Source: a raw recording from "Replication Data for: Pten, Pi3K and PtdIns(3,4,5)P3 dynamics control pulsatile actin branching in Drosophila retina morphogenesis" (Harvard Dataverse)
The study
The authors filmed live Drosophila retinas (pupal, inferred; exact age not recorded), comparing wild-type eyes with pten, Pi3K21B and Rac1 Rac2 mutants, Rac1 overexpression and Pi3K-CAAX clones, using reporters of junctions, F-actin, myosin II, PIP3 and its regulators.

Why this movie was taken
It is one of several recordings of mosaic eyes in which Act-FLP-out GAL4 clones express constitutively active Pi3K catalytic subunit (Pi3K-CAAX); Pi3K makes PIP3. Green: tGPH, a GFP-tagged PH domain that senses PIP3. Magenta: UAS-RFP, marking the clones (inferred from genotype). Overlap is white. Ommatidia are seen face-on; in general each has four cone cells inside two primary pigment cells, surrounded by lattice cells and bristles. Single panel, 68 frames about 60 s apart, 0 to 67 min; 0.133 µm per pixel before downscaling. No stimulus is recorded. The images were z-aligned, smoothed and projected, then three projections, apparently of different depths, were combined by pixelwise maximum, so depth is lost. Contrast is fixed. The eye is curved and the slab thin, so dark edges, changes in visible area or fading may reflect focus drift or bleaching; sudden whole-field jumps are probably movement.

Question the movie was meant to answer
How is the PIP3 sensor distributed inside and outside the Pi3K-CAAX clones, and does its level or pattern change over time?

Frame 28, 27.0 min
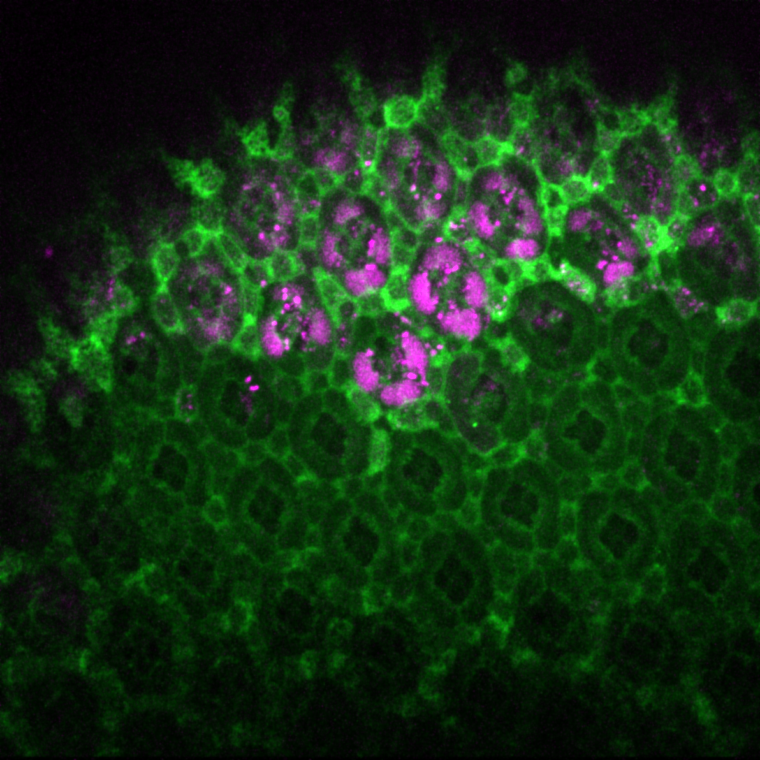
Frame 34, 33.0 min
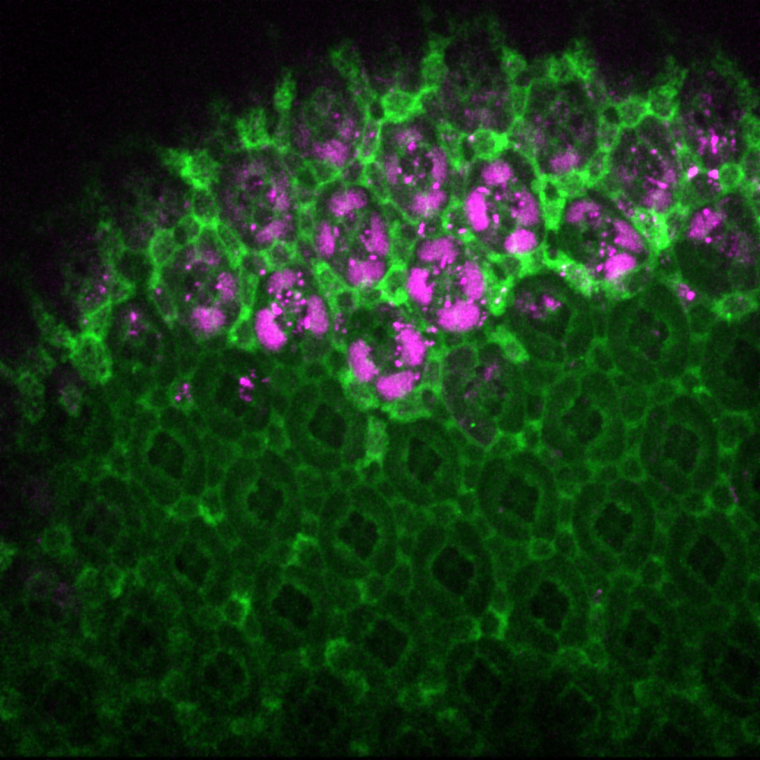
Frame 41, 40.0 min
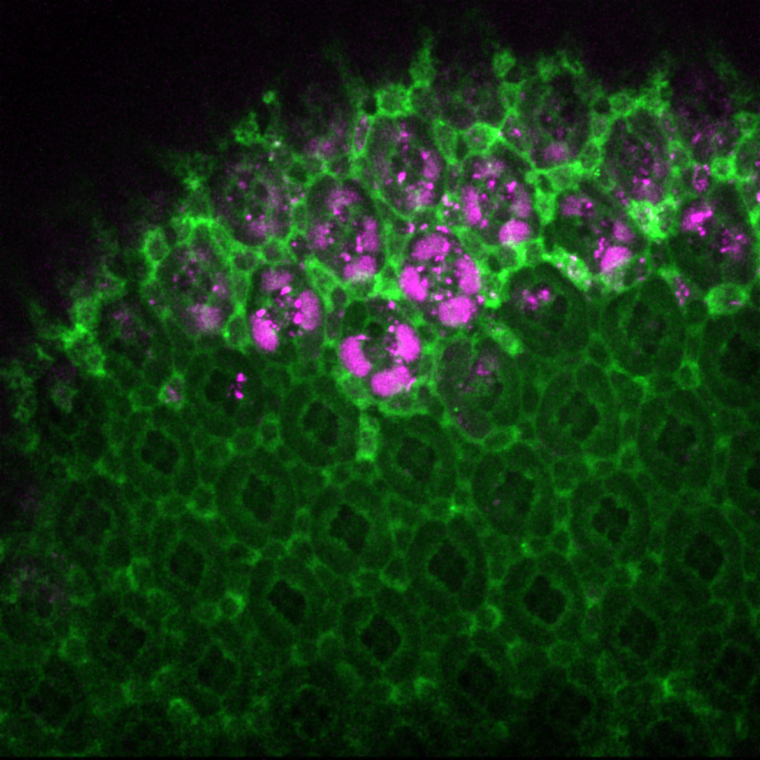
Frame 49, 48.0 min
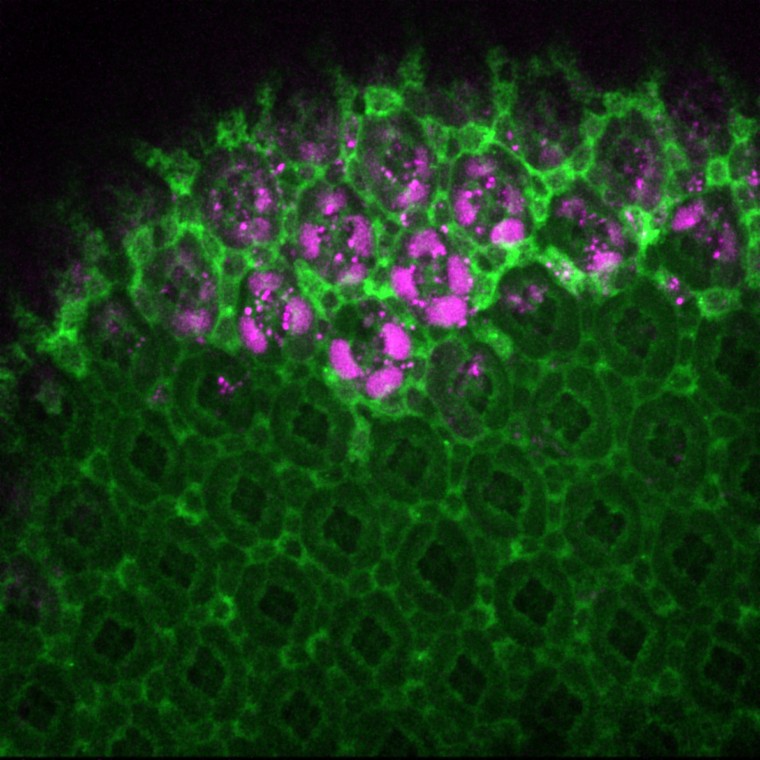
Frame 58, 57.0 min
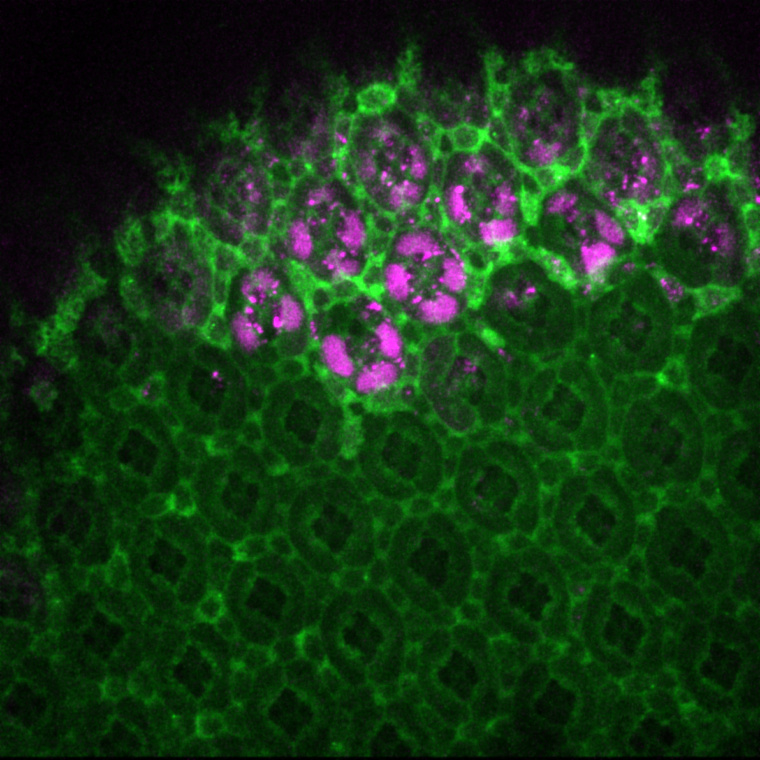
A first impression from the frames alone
A round tGPH-rimmed body condenses into a bright spot and vanishes within minutes. Frames: a small ring beside a lattice cell, clear by 38-42 min, becomes a compact filled spot at 44-45 min, is faint at 47 min and hard to find at 48 min, while adjacent membranes stay bright. It carries no obvious RFP. Knowledge: PIP3-rich cups and macropinosomes are round and tGPH-positive, but usually close and lose PIP3 faster. Inference: it could be a large PIP3-rich vesicle, a membrane bleb or the closing apex of a small cell. It occurs where PIP3 is constitutively high, but only this one is clear.

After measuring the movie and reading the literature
A budding round body flares, then disappears
In one place in one fly eye carrying patches of cells that overproduce the membrane signal PIP3, a small round body bulged from the cell lattice, separated in the image, flared with the PIP3 sensor for about two minutes and was gone three to four minutes later; whether it was taken up, burst or moved out of view is untested.

What could not be tested comes first. The frames merge three projections, with no neutral membrane or fluid marker and one-minute sampling. Projection could therefore have produced part of the picture: 'inside' a cell means only inside its outline, and a body moving in depth can seem to fill, brighten and shrink.

What is seen, in 1 body in 1 of 6 movies: beside a dark cell profile in a Pi3K-CAAX clone, a round tGPH body grows from the lattice edge. It is clear from about frame 29 and may be traceable to frame 19. It stays attached for about 12 minutes, separates as a ring at frames 42-44, becomes a saturated filled disc at 45-46 (fitted radius 7.0 to 8.5 px), is small and dim at 47-48 and absent by 50. The event is a flare followed by shrinkage rather than a condensation.

Integrated signal rises from a scattered 16-23k to at least 38k and falls to 2k in four minutes. Brightness and sharpness of the tissue around it stay flat and local displacement is at most one pixel, so bleaching, field focus and stage jumps do not explain it. Movement of the body alone in depth is not excluded.

Two readings are about equally likely. The first is a released membrane body with a real change in sensor (0.4). Akt-PH spikes on macropinosomes after closure in macrophages (PMC8355319), and neutrophil phagosomes gain and lose it within minutes (PMC12444860). The second is passage of the body through the slab (0.4). Measurements against the first are that the body steps back about 4 px towards the edge at frame 47, and that a look-alike in another Pi3K-CAAX movie also brightened, 157 to 240, and then vanished while its surroundings dimmed. Most of that look-alike's loss came with only slight dimming, so it does not settle the matter either way.

No clear repeat was found in the five other movies: three Pi3K-CAAX, one wild type, one pten3. Searches found the target first in its movie but were dominated by vertices, and sensitivity in wild type and pten3 is unknown. Neither frequency nor dependence on Pi3K-CAAX is shown.

The dataset record does not mention such bodies; the paper could not be read. What is left as new is at most one possible instance, in a living fly epithelium, of behaviour known in phagocytes. The raw z-stack would decide: continuity with a cell at another depth would refute release.

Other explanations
1. The body alone moves through or out of the imaged slab (rounded apex, bristle-group cell or protrusion), about 0.4. For: it lies beside a dark profile that may belong to a bristle group; a sphere leaving a slab also fills and shrinks; the movie_5 look-alike does this while its surroundings dim (90th percentile 158 to 108, frames 24-41), and it too brightens first. Against: tissue around the main body neither dims nor blurs, so it would have to move alone. Caution: most of the look-alike's own loss (224 to 88, frames 36-41) comes with only 124 to 108 in its surroundings, so it could be depth or a second real event.
2. Apoptotic fragment or delaminating cell, sensor changing by compaction or GFP quenching rather than PIP3, about 0.15. For: pupal retina removes excess lattice cells (established knowledge; age of this eye not recorded). Against: no death marker; no lattice-cell loss was measured.
3. Debris or part of a blood cell on the eye surface, about 0.03. For: motile tGPH-positive cells cross outside the tissue in the pten3 movie. Against: the body stays at one site for at least 12 min.
4. Field-wide focus shift, bleaching or stage jump, about 0.02: came out against in a check.

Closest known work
Nearest: PMC8355319 (opened, passages only): in cultured macrophages AktPH spikes on macropinosomes after closure, and macropinosomes over 1 um were counted by that spike. Same: large round PH-positive body, transient spike. Differs: cultured phagocyte, 3D, 5-10 s sampling, membrane marker. Left as new: only a possible single instance in a living fly epithelium.
PMC12444860 (opened, passages only): zebrafish neutrophil phagosomes recruit PHAkt-eGFP as the cup closes (45 s in its example), lose it by 1.5 min, and about 12% pulse again. Same: minute-scale burst and loss. Differs: immune cell, identified cargo.
PMC7614961 and PMC5813501 (abstracts only): PIP3 domains shape macropinocytic cups in amoebae.
PMC3260314 (abstract only): waves of PI3P, a different lipid, on worm corpse phagosomes.
PMC5712531 (abstract only): epithelial cells of the fly ovary engulf dying cells.
No open paper found shows this in fly retina.

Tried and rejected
Temporal-difference blob search over all six movies ranked the target first in its movie but mostly returned lattice vertices. Disc-versus-sector scores also mostly returned vertices: the target was first in a check, second in a check and outside the top 15 in the ratio ranking of a check, so none is used to claim absence. A check returned no output. The compact-component search put the target first and the movie_5 look-alike first in its movie, but other hits were vertices, so no rates are given. Disc fits at frames 33-42 and 48-51 were unstable and discarded. Half-radius values in a check mostly failed (nan) and were not used.

